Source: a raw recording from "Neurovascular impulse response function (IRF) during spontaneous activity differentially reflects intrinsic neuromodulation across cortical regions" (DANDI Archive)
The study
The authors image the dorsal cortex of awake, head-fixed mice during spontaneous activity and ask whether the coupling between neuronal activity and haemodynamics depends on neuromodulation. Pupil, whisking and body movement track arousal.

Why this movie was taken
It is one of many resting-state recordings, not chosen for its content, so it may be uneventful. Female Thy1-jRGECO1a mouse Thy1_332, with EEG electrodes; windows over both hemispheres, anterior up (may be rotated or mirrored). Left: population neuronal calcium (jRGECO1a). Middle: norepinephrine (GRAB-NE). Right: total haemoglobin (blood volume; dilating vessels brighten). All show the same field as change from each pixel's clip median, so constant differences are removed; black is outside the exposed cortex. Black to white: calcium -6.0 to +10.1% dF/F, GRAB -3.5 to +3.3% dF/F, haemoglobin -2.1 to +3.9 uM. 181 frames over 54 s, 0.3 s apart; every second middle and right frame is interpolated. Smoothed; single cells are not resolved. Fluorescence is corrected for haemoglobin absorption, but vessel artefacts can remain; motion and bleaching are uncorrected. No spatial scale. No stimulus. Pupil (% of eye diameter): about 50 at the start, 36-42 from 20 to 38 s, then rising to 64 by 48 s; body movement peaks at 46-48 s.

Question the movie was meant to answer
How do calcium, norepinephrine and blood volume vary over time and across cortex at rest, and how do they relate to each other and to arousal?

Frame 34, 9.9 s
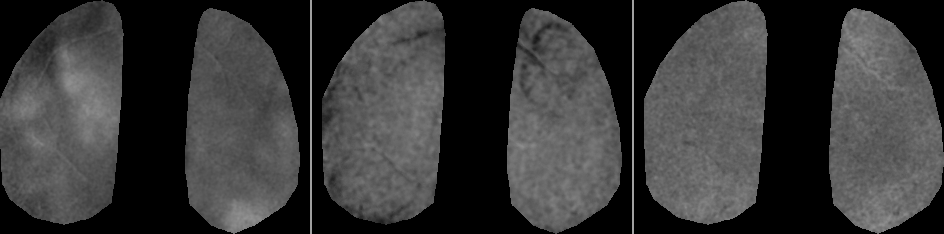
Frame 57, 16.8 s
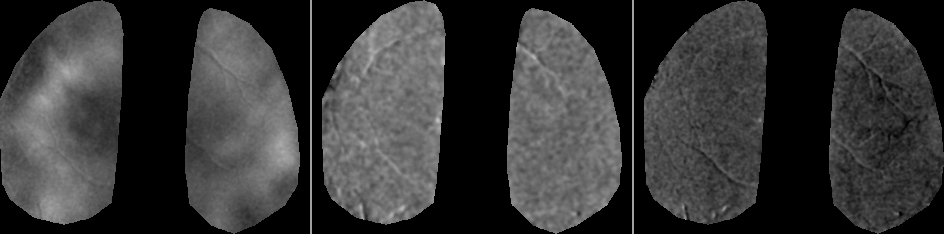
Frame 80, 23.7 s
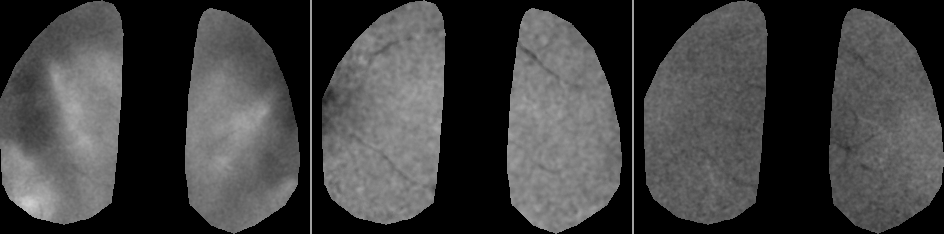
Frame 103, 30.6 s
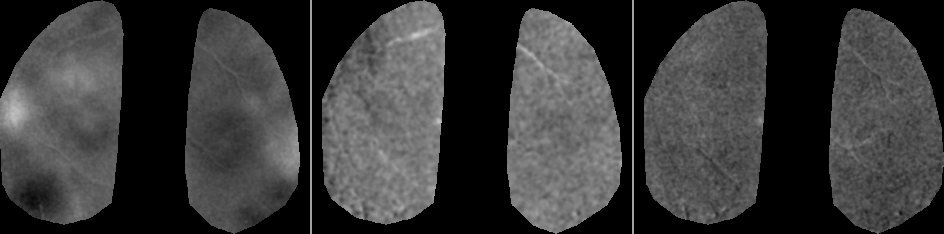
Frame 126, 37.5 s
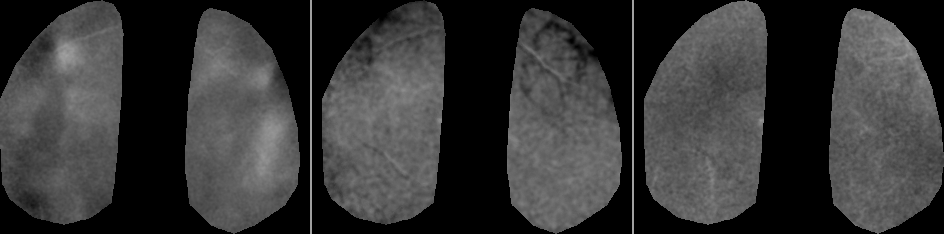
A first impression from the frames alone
Cortex switches between two opposing spatial modes, and the arousal surge is a prolonged stay in one of them. Seen: a lateral/anterolateral-on, central-off pattern (7.5, 16.8, 35.4 and 53-54 s) alternates with a medial-central-on, lateral-low pattern (23.1-23.7, 29.1, 38.4 and 45.0-49.2 s), roughly mirrored across hemispheres. During the movement-linked surge a lateral oval stays relatively dark while medial cortex exceeds the display range, and after the lull the pattern flips to lateral-on, medial-off. Inference: the arousal event may lengthen the dwell time of an existing network state rather than create a new map. The relative sparing of lateral cortex is unexpected if that oval is whisker cortex and the mouse was whisking, but no area map is given.

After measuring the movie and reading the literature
Medial cortex rises with movement; no two-state switch
In four of four two-hemisphere clips from two mice, brain activity at moments of arousal or movement rose about twice as much in medial as in lateral cortex, but in quiet periods the two regions varied independently or together and did not flip between two opposing states.

Tests the two-mode claim needs came out against it: raw opposition, 0 of 5 movies; two clusters beyond surrogate, 0 of 5; surge map matching the quiet mode, 1 of 5 and marginally. Atlas registration and whisker stimulation could not be done.

The frames are as described. Lateral exceeds medial at frames 26, 57, 119, 178, 181; medial exceeds lateral at 78, 80, 98, 129 and through the surge. But in quiet, raw medial and lateral calcium are nearly independent in this movie (r 0.11-0.19) and rise together in the other four (0.60-0.85). Choosing regions from other movies, from geometry, or from the poles of each movie's own quiet component gives -0.04 to 0.67, never a clear negative. Subtracting the global mean creates -0.65 to -0.94, the refuting condition the reader named. A relative opposition does remain after regressing the other pixels in 4 of 5 movies, and clustering beats surrogates at higher cluster numbers in some movies; neither gives two switching states.

The surge is real. The medial-high map appears in 4 of 4 bilateral movies from two mice. With regions from other movies and windows from the movement trace alone, medial exceeds lateral by 1.6-5.3%, and the difference follows movement with r 0.67-0.89. Lateral cortex also rises, about half as much. The 5.4 s run is event duration. Uneven gain explains part of the map (calcium lines).

Could processing make it? Global-mean removal makes the opposition, and relative grey levels make lateral cortex look off. Median subtraction is constant per pixel and cannot. Saturation understates medial values. Calcium keeps every third frame, so faster switching is untested. A 54 s excerpt holds few episodes. Haemoglobin residue at vessel scale is far too small; broad residue is not excluded for the late dip.

That dip, medial below lateral after a surge, occurs at 2 of 8 surge ends, too inconsistent to claim.

Seen: a medial-weighted rise with movement. Untested: cause, and the area names. The nearest paper opened, PMC10592480, in the same mouse line, reports strong paw-area activation with minimal net anterior lateral frontal activation in locomotion, and anterolateral resting fluctuations that fall with arousal. The latter drop is seen here in only 1 of 3 movies. Voltage imaging shows running does not depolarise barrel cortex (PMC5883328), so relative lateral sparing is unsurprising. The record does not mention such modes; its paper was not found. Little is left as new.

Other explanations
1. Longer dwell in an existing network mode (first reader), about 10%. Needs discrete modes (0 of 5), raw opposition (0 of 5) and a surge map matching the quiet mode (1 of 5, marginally; the fifth, 16137850, used high-global frames). For: the 5.4 s run is the longest; relative opposition in 4 of 5. Against also: PC1 explains 59% of the main surge map, and a large sustained rise makes map similarity saturate, so 'dwell' is event duration.
2. Amplified quiet global signal (uneven gain), about 10% as the whole account, probably part of it. For: quiet slope on the global mean predicts the event map with r=0.52, 0.26, 0.73, 0.67. Against: it under-predicts contrast in 4 of 4 (main 5.9/4.5 predicted, 7.4/2.9 seen) (calcium-only lines).
3. Haemoglobin artefact, under 5% as the main cause. For: in main blood volume is also medial in the surge (broad r 0.79) and still medially raised (1.13 vs 0.21 uM) when medial calcium is dark at 51-54 s. Against: fine-scale coupling predicts a medial-lateral difference of 0.06 and -0.11% against 4.49 and -2.27% seen. Broad capillary residue is not excluded, especially for the late dip.
4. Processing (see full report): global-mean removal or relative contrast produces the 'opposition'; it does not produce the raw surge.
5. Sparing of whisker cortex in particular: cannot tell; area unidentified and whisking hardly rose (0.06 to 0.09).

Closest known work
PMC10592480 (opened; nearest): Thy1-jRGECO1a, awake widefield calcium plus haemodynamics. Same: locomotion strongly activates hindpaw/forepaw cortex with 'only minimal net activation' of anterior lateral frontal cortex; resting fluctuations are strongest in anterior lateral frontal, lateral somatosensory and visual cortex, bilaterally symmetric; anterior lateral frontal ones fall with locomotion/arousal and return afterwards; reciprocal rest states linked to pupil. Differs: states are 10 s correlation patterns, not instantaneous maps; instantaneous activity did not separate its two rest states; running wheel. Left as new: nothing secure; only the inconsistent medial dip after a surge (2 of 8 surge ends) was not seen in the passages read.
PMC5883328 (opened): voltage imaging; arousal only hyperpolarises barrel cortex while V1 and auditory cortex first depolarise. Same: area-dependent effect with whisker cortex not depolarised. Differs: voltage, mapped areas; here lateral calcium rises.
PMC10120783 (opened): spontaneous locomotion start gives a widespread calcium rise; S1 nodes are largest in steady walk. Differs: GCaMP6f, treadmill.
PMC12871110 (opened in part): recurring cortex-wide motifs in resting recordings by CNMF. Differs: multiple motifs, disease-model question.

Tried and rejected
Against my reading: silhouettes above every surrogate at k=3-6 in other5 (16137872), k=4-6 in other6 (16137850) and k=4-5 in other2 (16137895), at or just above it at k=6 in main (0.116 against 0.112); so some cluster structure beyond Gaussian may exist, with more than two groups (only 15 surrogates). Other6 bimodality 0.55 exceeds its surrogate range 0.42-0.53. Relative (partial) opposition in 4 of 5 movies. The anterolateral drop in frame-to-frame SD during the surge holds in 1 of 3 movies: main 1.56 to 0.61 (quiet 5-95% 0.91-2.16), not other5 (0.99 to 0.92) or other3 (1.01 to 1.23), so the resting-fluctuation part of the known result is not reproduced here. Fine-scale calcium-haemoglobin r varies in sign (-0.17 to 0.13). Movement bins lag +1 correlations are 0.56, 0.29, -0.26, 0.44.

Corrected: a check's PCA section crashed, rerun as a check. A check's calcium-haemoglobin lines used a 10 px wrong panel offset, replaced by a check (mismatch 0). Event windows in checks were chosen by eye from calcium; a check repeats the test with movement-only windows and regions from the other movies.

Not possible: whisking-locked or transition statistics (few episodes, 2 s bins), atlas registration, whisker stimulation. The mutant-sensor control has no calcium panel and was not opened.

